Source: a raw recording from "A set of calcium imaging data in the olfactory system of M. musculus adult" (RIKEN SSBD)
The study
Two-photon GCaMP imaging in living mice of sensory neurons, their axon terminals in glomeruli, and mitral/tufted cells, comparing activity during nasal airflow (natural breathing, artificial sniffing or continuous flow) and during odors at several dilutions.

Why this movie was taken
It is one odor trial of a series. Mitral/tufted cells (probably their dendrites in glomeruli, inferred) express GCaMP3, brighter when calcium rises, in a tracheotomized mouse under artificial sniffing, about one cycle per 0.6 s (inferred). The odor is hexylaldehyde, 1:100 (dilution inferred from the file name). Stimulus times are not recorded; onset near 55 s is inferred from other sampled trials, and offset is unknown. Both panels show the same 509 x 509 µm field. Left: fluorescence in gray. Right: dF/F against the 48-53 s mean; black no change, red to yellow to white increase, blue to cyan decrease. The 88 frames, 0.429 s apart, cover 39.9-77.3 s of an 81 s recording. They are 3-frame running means, without motion or bleaching correction; single sniffs cannot be resolved, and fast flicker or banding may be aliasing.

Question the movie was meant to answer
Does fluorescence change around the inferred odor time, and if so where, in which direction, and for how long?

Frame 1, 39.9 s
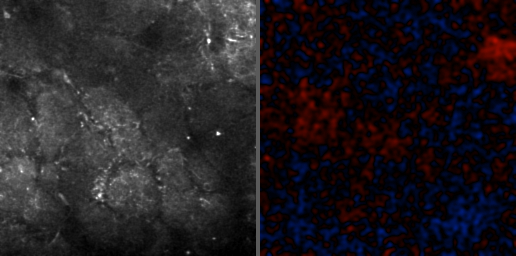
This is the input layer of the olfactory bulb, where sensory axons carrying the same odorant receptor converge on one glomerulus and release glutamate onto the apical tufts of mitral and tufted cells. Those cells, carrying GCaMP3 here, pass the message to the cortex, while periglomerular and other interneurons, not labelled as far as we know, restrain both the axon terminals and the tufts. The resting fluorescence fits dendritic neuropil: rounded territories roughly 100 µm across, one rimmed by bright puncta that are probably processes cut in cross-section.

In other work, sensory neurons respond to airflow pressure as well as odor, so artificial sniffing alone can drive this circuit. The experiment asks what hexylaldehyde, an aliphatic aldehyde, adds to that drive, and in which glomeruli.

About 15 s before the inferred onset, the network is at rest but not silent. Calcium sits modestly above the later reference level in a patch beside the bright fibers at the field's edge, more weakly across a group of neighboring territories, and slightly below it in another region. Bleaching alone would not give such patchy, two-signed differences; wandering airflow-driven or spontaneous activity probably contributes, though slight tissue movement could too. No odor-like response is visible.

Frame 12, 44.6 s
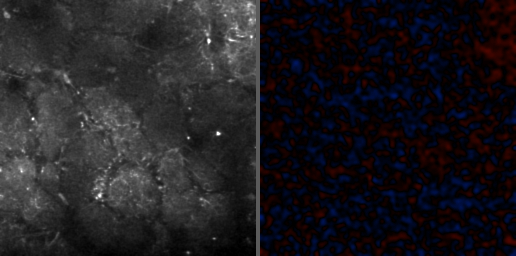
The mitral/tufted network stays in its resting state, and the tuft territory beside the bright fibers is the least steady part of it. Its calcium signal is raised at 39.9 s, nearly at reference by 40.8 s, then partly returns near 41.6, 42.9 and 44.6 s with weaker moments between, without building up. The broader rise across the neighboring territories is gone within a second, and the region below reference drifts back more slowly; neither comes back clearly.

Waxing about every 1.5 s is what a 0.6 s sniff cycle would look like when sampled every 0.429 s, so this glomerulus may be following airflow, with its sensory axons releasing glutamate at each artificial sniff. That is a guess: spontaneous bursts or slight tissue movement among those bright fibers could do the same. The resting anatomy is unchanged, and no territory shows a sustained, odor-like rise.

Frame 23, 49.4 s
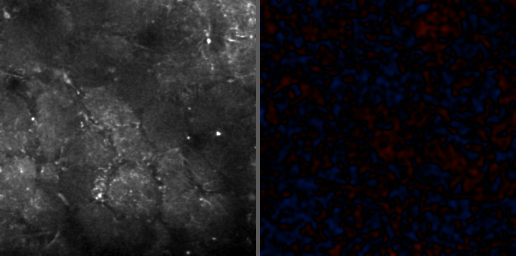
The mitral/tufted network remains at rest, but the tuft territory beside the bright fibers keeps a regular beat. Its calcium signal returns near 45.9, 47.6 and 48.9 s, continuing the earlier returns at 41.6, 42.9 and 44.6 s, so it waxes about every 1.5 s on a slowly falling level. A 0.6 s sniff cycle sampled every 0.429 s should alias to 1.51 s, so airflow-driven glutamate release at each artificial sniff is the likeliest cause. The averaging leaves only about a fifth of such an alias, so the real modulation is probably several times the few percent seen here. Bright immobile puncta show no matching wobble, which argues against tissue movement. Another fast body rhythm could alias the same way, and the sniff times themselves are not recorded.

A neighboring, dimmer territory, partly below reference at 47.6 s, shows a faint compact rise at 49.4 s without that beat. Separate sensory inputs could let two glomeruli differ in this way, but one brief patch is near noise level.

The generally smaller deviations from 48.5 s are expected as the frames enter the reference window, so they do not show the network quieting. No odor-like response has begun.

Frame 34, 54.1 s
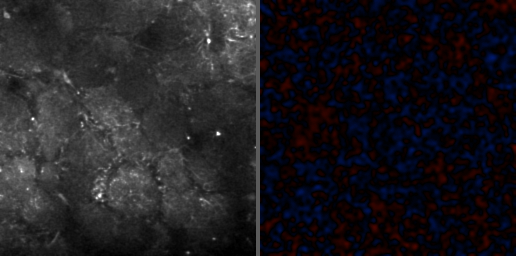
The mitral/tufted network stays at rest up to the edge of the inferred odor time, and no territory holds a calcium change. The tuft territory beside the bright fibers continues its small waxing near 50.6, 51.9 and 53.6 s, in step with its earlier beat, so probable airflow drive persists. The faint rise in the dimmer territory at 49.4 s is gone by 50.2 s, so it was no larger than the passing fluctuations that follow. Weak rises and dips appear in other tuft regions near 51.9 and 52.4 s and fade within about a second. They may be brief airflow-driven or spontaneous glutamate input, but noise would look much the same.

From about 53.2 to 54.1 s a rise of two to three percent overlaps an elongated tuft territory among the brighter glomeruli. It is too weak to call a response.

Most of this interval defines the reference, so its flatness says little. The 54.1 s frame lies just outside that window and still shows no consistent shift, with the resting anatomy in place. The tissue is therefore stable enough over these seconds for a glomerulus-shaped, sustained rise to stand out if hexylaldehyde recruits one.

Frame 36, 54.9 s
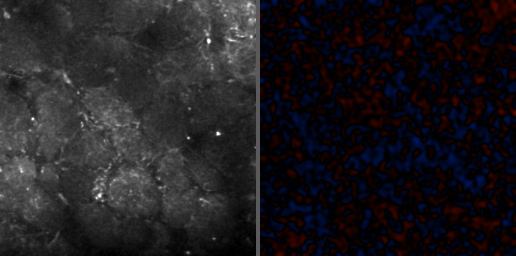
The mitral/tufted network is still at rest as the inferred odor time arrives, with no glomerulus-wide rise. The slight calcium elevation in the elongated tuft territory is gone by 54.5 s, so it was a passing fluctuation and not the front of a response.

The tuft patch beside the bright fibers, the least steady area earlier, dips about 5% below reference at 54.5 s and is back by 54.9 s, which fits its regular waxing and waning. The separate glomerulus at the fibers' corner stays two to three percent above reference, within its own resting range. Tufts just above and beside the rimmed glomerulus dip faintly at 54.5 s and remain partly low at 54.9 s. Interneuron inhibition or a lull in sensory input could lower calcium there, but the dip follows no single glomerulus, and neighboring frames share averaged data.

Silence now does not mean these glomeruli ignore hexylaldehyde: the onset is only inferred, and odor delivery by a sniff, receptor transduction and GCaMP3's rise all probably add delay.

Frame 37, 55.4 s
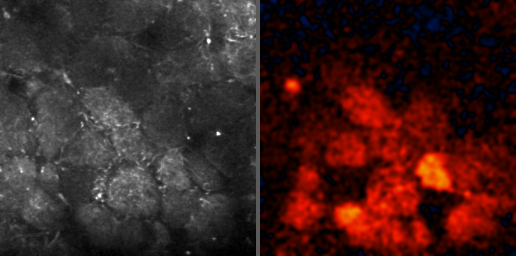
The mitral/tufted network has begun responding, apparently to hexylaldehyde: within one 0.43 s step, calcium rises across many tuft territories. Odor-driven sensory axons are probably releasing glutamate onto the tufts, which depolarize and admit calcium through glutamate receptors and voltage-gated channels.

The rise is strongest in the compact glomerulus beside the rimmed one, now visibly brighter in raw fluorescence, and in part of a dim territory on its other side. The rimmed glomerulus and several others rise moderately. A small spot, perhaps a cell body or the edge of a glomerulus, also lights up apart from the main group.

Two territories bordering active ones stay near reference, as does most tissue around the bright fibers. These sharp borders argue against movement and fit glomeruli with different receptor inputs, though inhibition could also hold some down. The weaker haze between them may be out-of-focus dendrites.

Frame averaging blurs the onset and dilutes early amplitudes, so this ranking is provisional.

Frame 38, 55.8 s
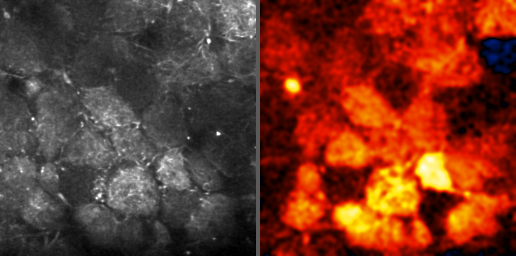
The mitral/tufted response to hexylaldehyde strengthens and widens within one step, and one territory moves the opposite way. The compact glomerulus beside the rimmed one still leads. The rimmed glomerulus and the dim territory on its other side follow, so sensory drive probably still outweighs inhibition there.

The tissue around the bright fibers, near reference at 55.4 s, has now mostly joined, so its earlier silence was not selectivity. Slower or weaker input could delay it, but if each frame is scanned from that side, a signal starting mid-frame would appear later there without any biological delay.

A sharply bordered, glomerulus-sized patch beside those fibers falls below reference as its neighbors rise. Interneurons driven by active glomeruli may be inhibiting these tufts, or their own tonic or airflow-driven input may have dropped. Its shape argues against movement, but it must persist to count as suppression. Several other territories stay near reference, so the response remains selective.

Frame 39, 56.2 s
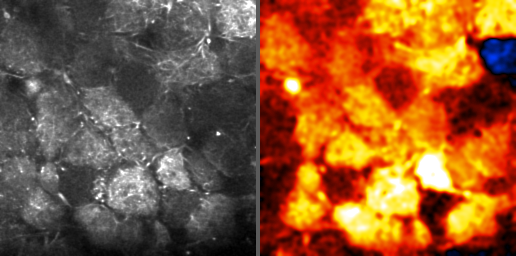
The mitral/tufted response to hexylaldehyde is still growing, and excitation and suppression are separating more clearly. Calcium rises further in nearly every recruited territory. The compact glomerulus beside the rimmed one and the small isolated spot exceed the display range, and the tissue around the bright fibers has largely caught up. Continuing glutamate release over successive sniffs probably drives this, but three-frame averaging alone would turn an abrupt onset into a ramp of about this length.

The patch beside those fibers falls further below reference while keeping its sharp outline, so suppression is now more likely than a passing dip. A drop requires some calcium signal to lose, so these tufts were probably active before the odor; inhibition or reduced airflow drive could explain it.

Territories bordering the compact and rimmed glomeruli stay far weaker than their neighbors. The faint rise in some of them may be out-of-focus signal, so recruitment is broad but still glomerulus-specific.

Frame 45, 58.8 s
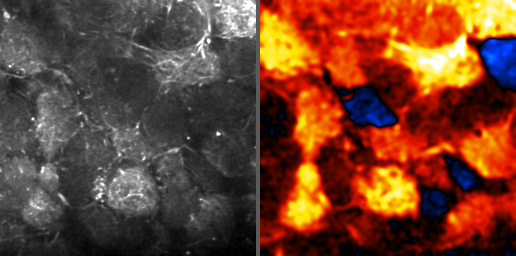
The mitral/tufted response peaks near 56.7 s, then splits by glomerulus into brief excitation, lasting excitation and suppression. The compact glomerulus falls from the strongest signal to a weak rise by 58.8 s, and the dim territory beside the rimmed one and the small spot also fade. The rimmed glomerulus and the tissue around the bright fibers decline only slowly, so the odor has probably not simply ended.

The oval territory reverses: clearly excited at 56.2 s, it crosses reference by 58.0 s and keeps falling. A weaker riser flanking the compact glomerulus also goes below reference, as does its other neighbor, which never clearly rose; haze from active dendrites may have masked that suppression earlier. The patch beside the fibers stays suppressed.

GCaMP3 decay could explain fading after a short burst, but not the undershoot. Delayed interneuron inhibition, of tufts or of sensory terminals, probably overtakes excitation there, although weakening sensory or airflow input could contribute.

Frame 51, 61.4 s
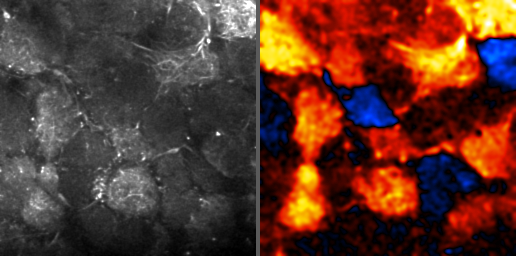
The mitral/tufted cells of the compact glomerulus, which led the response, now join the suppressed group. Their weak remaining rise disappears by about 59.7 s. By 60.5 s they are below reference together with both flanking territories, forming one continuous suppressed area that persists at 61.4 s. GCaMP3's own decay can return a signal to baseline but not below it, so these tufts have lost calcium they held before the odor. Delayed interneuron inhibition probably contributes, but receptor fatigue, or a calcium-activated potassium current left by the strong burst, would fit too.

The rimmed glomerulus declines steadily but stays excited, while other territories, including the tissue around the bright fibers, hold or fade slowly. Input therefore probably continues, and strong early excitation does not predict lasting output. The earlier suppressed patches remain low with sharp borders.

A territory at the field's opposite edge sinks more gradually below reference; slow inhibition, fading haze or bleaching could explain that.

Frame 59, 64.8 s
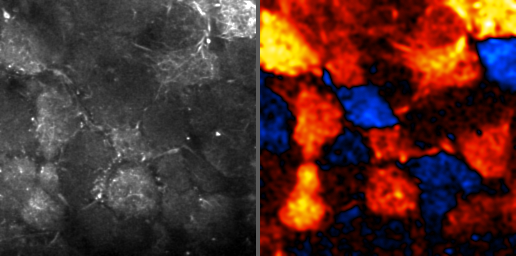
The mitral/tufted network is settling into a lasting pattern of excitation and suppression, with excitation slowly withdrawing from some glomeruli. The rimmed glomerulus weakens further, and the signal over the puncta beside it drains steadily, from about 28% at 61.4 s to near reference by 64.8 s. A small hot spot inside it persists, perhaps a thick dendrite or one cell's tuft, so calcium need not fall equally within one glomerulus. The networked territory beside the bright fibers also fades, while the two corner glomeruli stay strongly excited, so no shared drop marks odor offset.

A dim territory between the rimmed glomerulus and its elongated neighbor slips below reference in scattered spots and fills in by about 64 s, then holds. Slow interneuron inhibition may be overtaking its weak drive, or fading haze may be unmasking earlier suppression; bleaching could add to so shallow a drop. The older suppressed patches neither recover nor spread much, which suggests inhibition or reduced input is sustained rather than a brief rebound.

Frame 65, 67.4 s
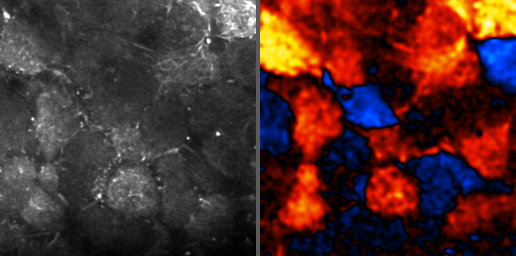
The mitral/tufted network holds its split state about 12 s after the response began, with excitation still ebbing in some glomeruli and suppression creeping into weakly driven tissue. The corner glomeruli stay strongly excited, so there is still no common drop that would mark odor offset. The bottle-shaped pair of territories below the elongated one and the networked territory beside the bright fibers weaken gradually. Receptor adaptation or growing presynaptic inhibition could each trim glutamate release there.

The puncta beside the rimmed glomerulus continue a steady decline, crossing reference near 65.2 s and reaching about 11% below it by 67.4 s. Dim tissue beneath that glomerulus follows in a patchier, shallower way. Lateral inhibition could produce this, but bleaching, or a slight focus shift among the bright puncta, would also fit.

The rimmed glomerulus itself barely changes. The suppressed patch beside the bright fibers sits about 30% below reference and no longer shows the 1.5 s waxing it had before the odor. If that beat was airflow-driven, these tufts have lost their response to each sniff as well as their resting calcium, whether because sensory input has fallen or because inhibition blocks it. The other large suppressed areas also stay confined, with little recovery.

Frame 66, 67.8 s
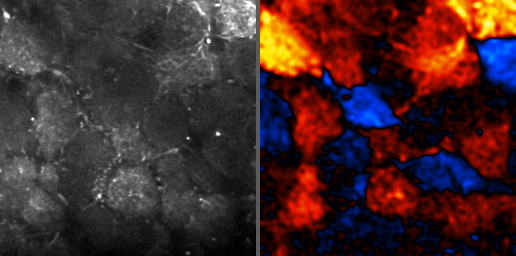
The mitral/tufted network shifts in one step, the first change that looks like odor offset. Several moderately excited territories lose calcium signal together: the elongated one, the bottle-shaped pair, the rimmed glomerulus and its small neighbor above. Earlier fading was piecemeal, so a shared fall in sensory glutamate release is now plausible.

One glomerulus beside the rimmed one does the opposite. It borders the compact glomerulus that led the response but is a separate territory: it stayed near reference at odor onset and was then mildly suppressed. It now goes from about 7% below reference to 8% above and brightens in raw fluorescence, while the compact glomerulus just above it stays suppressed. This could be an offset rebound, with inhibition lifting or hyperpolarized dendrites firing as they recover. Residual odor, falling to a level that excites these cells, would also fit.

Opposite signs argue against a simple brightness loss, and the tissue shows no measurable sideways jump. The corner glomeruli fall only by about a tenth and stay strongly excited, perhaps through slower input decay or because the scan reaches them earlier in the frame. Frame averaging softens any abrupt change, so offset remains provisional.

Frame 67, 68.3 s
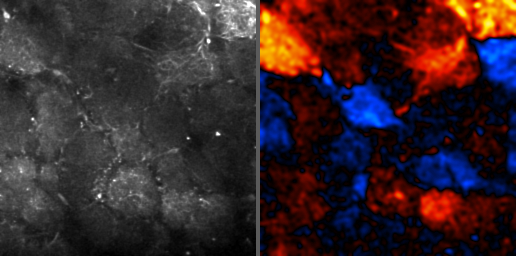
The mitral/tufted network now looks as if it is leaving the odor state, because the shared decline deepens in a second step. Calcium falls to near reference in the elongated territory and in the small glomerulus above the rimmed one. The bottle-shaped pair, the rimmed glomerulus and the territory near the opposite edge also weaken. Falling glutamate release from sensory axons would explain this better than separate adaptation in each glomerulus. The corner glomeruli also dim but stay strongly excited, perhaps because stronger input or dendritic calcium takes longer to clear.

The glomerulus below the compact one, barely excited at odor onset, instead rises sharply to about 30% above reference, with a clear border and brighter raw fluorescence. The compact glomerulus, which led the odor response, stays below reference. That supports a glomerulus-specific off-response in cells that hexylaldehyde did not clearly excite: release from inhibition, rebound firing or excitation by residual odor remain possible.

The older suppressed patches barely recover, so inhibition or reduced input outlasts the first loss of excitation. Frame averaging leaves their exact order uncertain.

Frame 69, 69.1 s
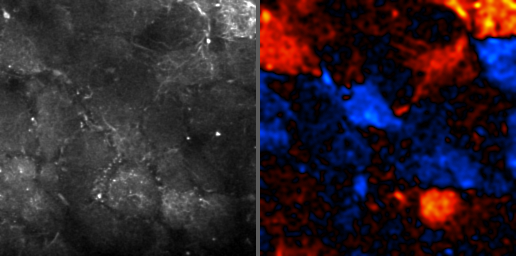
The mitral/tufted network continues to leave the odor state, and the fall in excitation now reaches strongly driven cells. The corner glomerulus opposite the bright fibers drops to about 27% and the networked territory beside the fibers to about 20%. The glomerulus at the fibers' own corner falls more slowly and is still about 44% above reference. Ending sensory glutamate release now fits better than separate adaptation, with lingering input or slow dendritic and GCaMP3 decay explaining the laggard.

The rimmed glomerulus is near reference except for its small hot spot, so a few dendrites probably hold calcium longer than the rest of the tuft. The elongated territory slips slightly below reference, perhaps because inhibition outlasts its drive, though bleaching could contribute.

The off-response glomerulus strengthens again to about 41% by 69.1 s, so this is no momentary flicker. The compact glomerulus above it, the strongest early responder, stays suppressed, as do the sharply bordered patches elsewhere. Early excitation and off-response therefore occur in different glomeruli here, and release from inhibition, if that is the cause, has so far appeared in only one. In other work with a calcium dye, only about 2% of odor-responding glomerular regions showed off-responses [PMC3578271].

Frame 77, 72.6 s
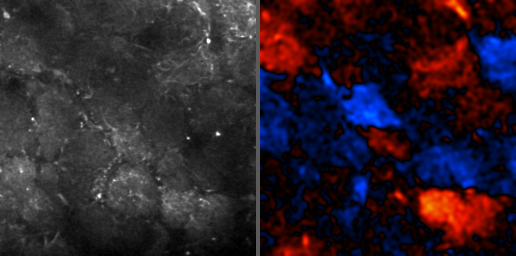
The mitral/tufted network keeps leaving the odor state, while a second glomerulus joins the off-response. The territory flanking the off-response glomerulus, excited early by the odor and down to about 6% at 69.1 s, climbs to about 24% by 72.6 s. The off-response glomerulus itself reaches 45-48% between about 69.6 and 71.3 s and then softens, with peaks near 70.0 and 71.3 s. That spacing resembles the beat seen before the odor beside the bright fibers, so renewed airflow-driven input at each sniff probably contributes. A rise built over seconds fits such returning drive, or slow recovery from inhibition, better than a single rebound burst. The small glomerulus above the rimmed one, excited during the odor and back at reference by 68.7 s, also turns weakly positive again from about 70 s.

The laggard glomerulus at the fibers' corner falls from about 44% to 5%, leaving a bright fiber-like strip beside it, perhaps a slowly clearing dendrite or slight movement. This strengthens the case for odor offset. Suppression persists in the compact glomerulus directly above the pair and in the central patch, while the patch beside the fibers has begun to recover slightly. Recovery is glomerulus-specific.

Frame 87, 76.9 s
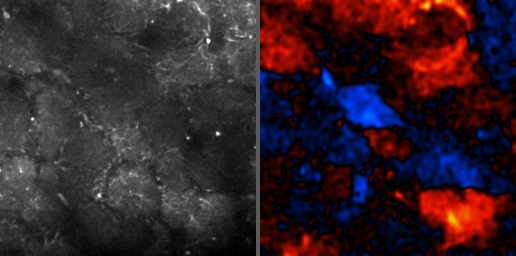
The mitral/tufted network is not simply relaxing after the odor: glomeruli continue to move in opposite directions. The suppressed patch beside the bright fibers recovers from about 22% to 7% below reference, and a small waxing about every 1.5 s reappears as it does so. The same beat, in nearly the same phase, was present there before the odor, so returning airflow-driven input is the likeliest reason, with inhibition lifting as a partner or alternative. The neighboring networked territory also regains calcium slowly, and tufts along the adjoining edge rise most clearly from about 75 s.

The laggard corner glomerulus loses its remaining excitation by about 73.4 s and dips below reference, its raw haze thinning to the distinct fibers seen at rest. Afterhyperpolarization, late inhibition or a small focus shift could each contribute.

The off-response persists in both glomeruli at about 30% above reference, with its strongest point moving by 73.4 s to a small bright spot at their shared border, perhaps a cell body or thick dendrite. The compact glomerulus above them stays suppressed, and the central patch more deeply so. More than 20 s after onset, and about 9 s after the apparent offset, this circuit has not returned to its pre-odor state.

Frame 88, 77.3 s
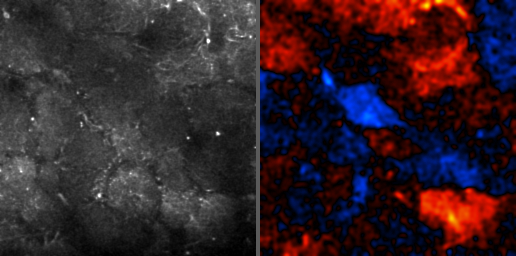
The mitral/tufted network does not visibly change in this last step. The off-response in two neighboring glomeruli, the regained calcium in the networked territory beside the bright fibers, and the suppression of the central patch and of the compact glomerulus above the off-response pair all persist. The patch beside the fibers sinks again by a few percent, in keeping with its returning beat.

The recording therefore ends with the circuit still away from its pre-odor state. Hexylaldehyde apparently excited some glomeruli briefly and others for over ten seconds, suppressed others, and left some active after the apparent offset. Long-lasting inhibition, altered airflow-driven input or residual odor could each sustain this pattern. Its sharp glomerular borders and opposite signs argue against bleaching or movement as the main cause, and sideways drift over the recording stays below about 1 µm, but a slow focus shift could shade the weaker changes. The larger changes far exceed the wandering seen before onset, which in the traced territories stayed within about 11%, so spontaneous activity could explain only the weakest of them.

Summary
Sensory axons release glutamate onto mitral/tufted tufts in glomeruli, and local interneurons restrain both. GCaMP3 reports the tufts' calcium. From 39.9 to 54.9 s the network rests, but the patch beside the bright fibers waxes about every 1.5 s, as a 0.6 s sniff cycle would appear at this frame rate. At 55.4 s many territories rise within one frame interval, and by 55.8 s that patch falls below reference. Excitation peaks near 56.7 s, then the glomeruli diverge. The compact glomerulus beside the rimmed one, the strongest early responder, fades, is suppressed by 60.5 s and stays so to the end. Corner glomeruli stay excited for over ten seconds. Continuing sensory input with delayed inhibition probably explains this, though adaptation could contribute.

From 67.8 s, several excited territories decline together, probably marking odor offset. A different glomerulus, just below the compact one, turns positive instead: it was barely excited at onset and mildly suppressed during the odor. A flanking territory, moderately excited by the odor, fades and then rises again from about 69.6 s. At 77.3 s the central patch remains suppressed and the off-response persists.

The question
Yes, fluorescence changes around the inferred odor time, in both directions and by glomerulus. The movie answers where and in which direction clearly, but duration only partly. The 54.9 s frame shows no response; 55.4-56.7 s show onset and peak. Excitation lasts about two and a half seconds in the central patch before it reverses, about four in the compact glomerulus, and about seventeen in the glomerulus at the fibers' corner; the opposite corner is still weakly excited at the end. The 67.8-69.1 s frames suggest offset, but suppression and off-responses outlast the movie. Two repeat trials of the same field show onset within one frame of this time, the same suppressed patches and off-response glomerulus, and a turn at 67.4-67.8 s. The response is therefore almost certainly stimulus-locked, although stimulus times are not recorded and there is no blank trial to separate odor from a delivery artifact such as a flow change.

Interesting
1. The odor silences tufts that appear to follow airflow. The patch beside the fibers carries the clearest 1.5 s beat before odor; during suppression, to about -30%, the beat disappears, and it returns in nearly the same phase as the patch recovers. The repeats agree. The central patch has a weaker beat, is excited for about 2.5 s, then suppressed and loses its beat too. Suppression and loss of rhythm: confident; airflow as its source: likely; cause of suppression: uncertain. Other work supports airflow-driven basal activity that differs between glomeruli [PMC13116878]. Test: log sniffs, image faster, stop airflow, image sensory terminals, or block GABA receptors.

2. Early excitation and off-response occupy neighboring but different glomeruli. The compact glomerulus leads and then stays suppressed; the one below it, silent at onset, rises to about 48% after offset. It could signal odor ending through rebound, release from inhibition or restored airflow drive, since it then waxes about every 1.5 s; residual odor is an alternative. In other work off-responses were rare, about 2% of responding glomerular regions [PMC3578271]. Sequence: confident; cause: uncertain. Test: vary odor duration with logged valve times, monitor odor concentration and record membrane voltage.

3. The rimmed glomerulus keeps a small hot spot as its surrounding neuropil fades (68.3 s). Sister cells may respond differently within one glomerulus, or a thick dendrite may clear calcium slowly. Low confidence. Test: sparse labeling and faster, motion-corrected imaging.

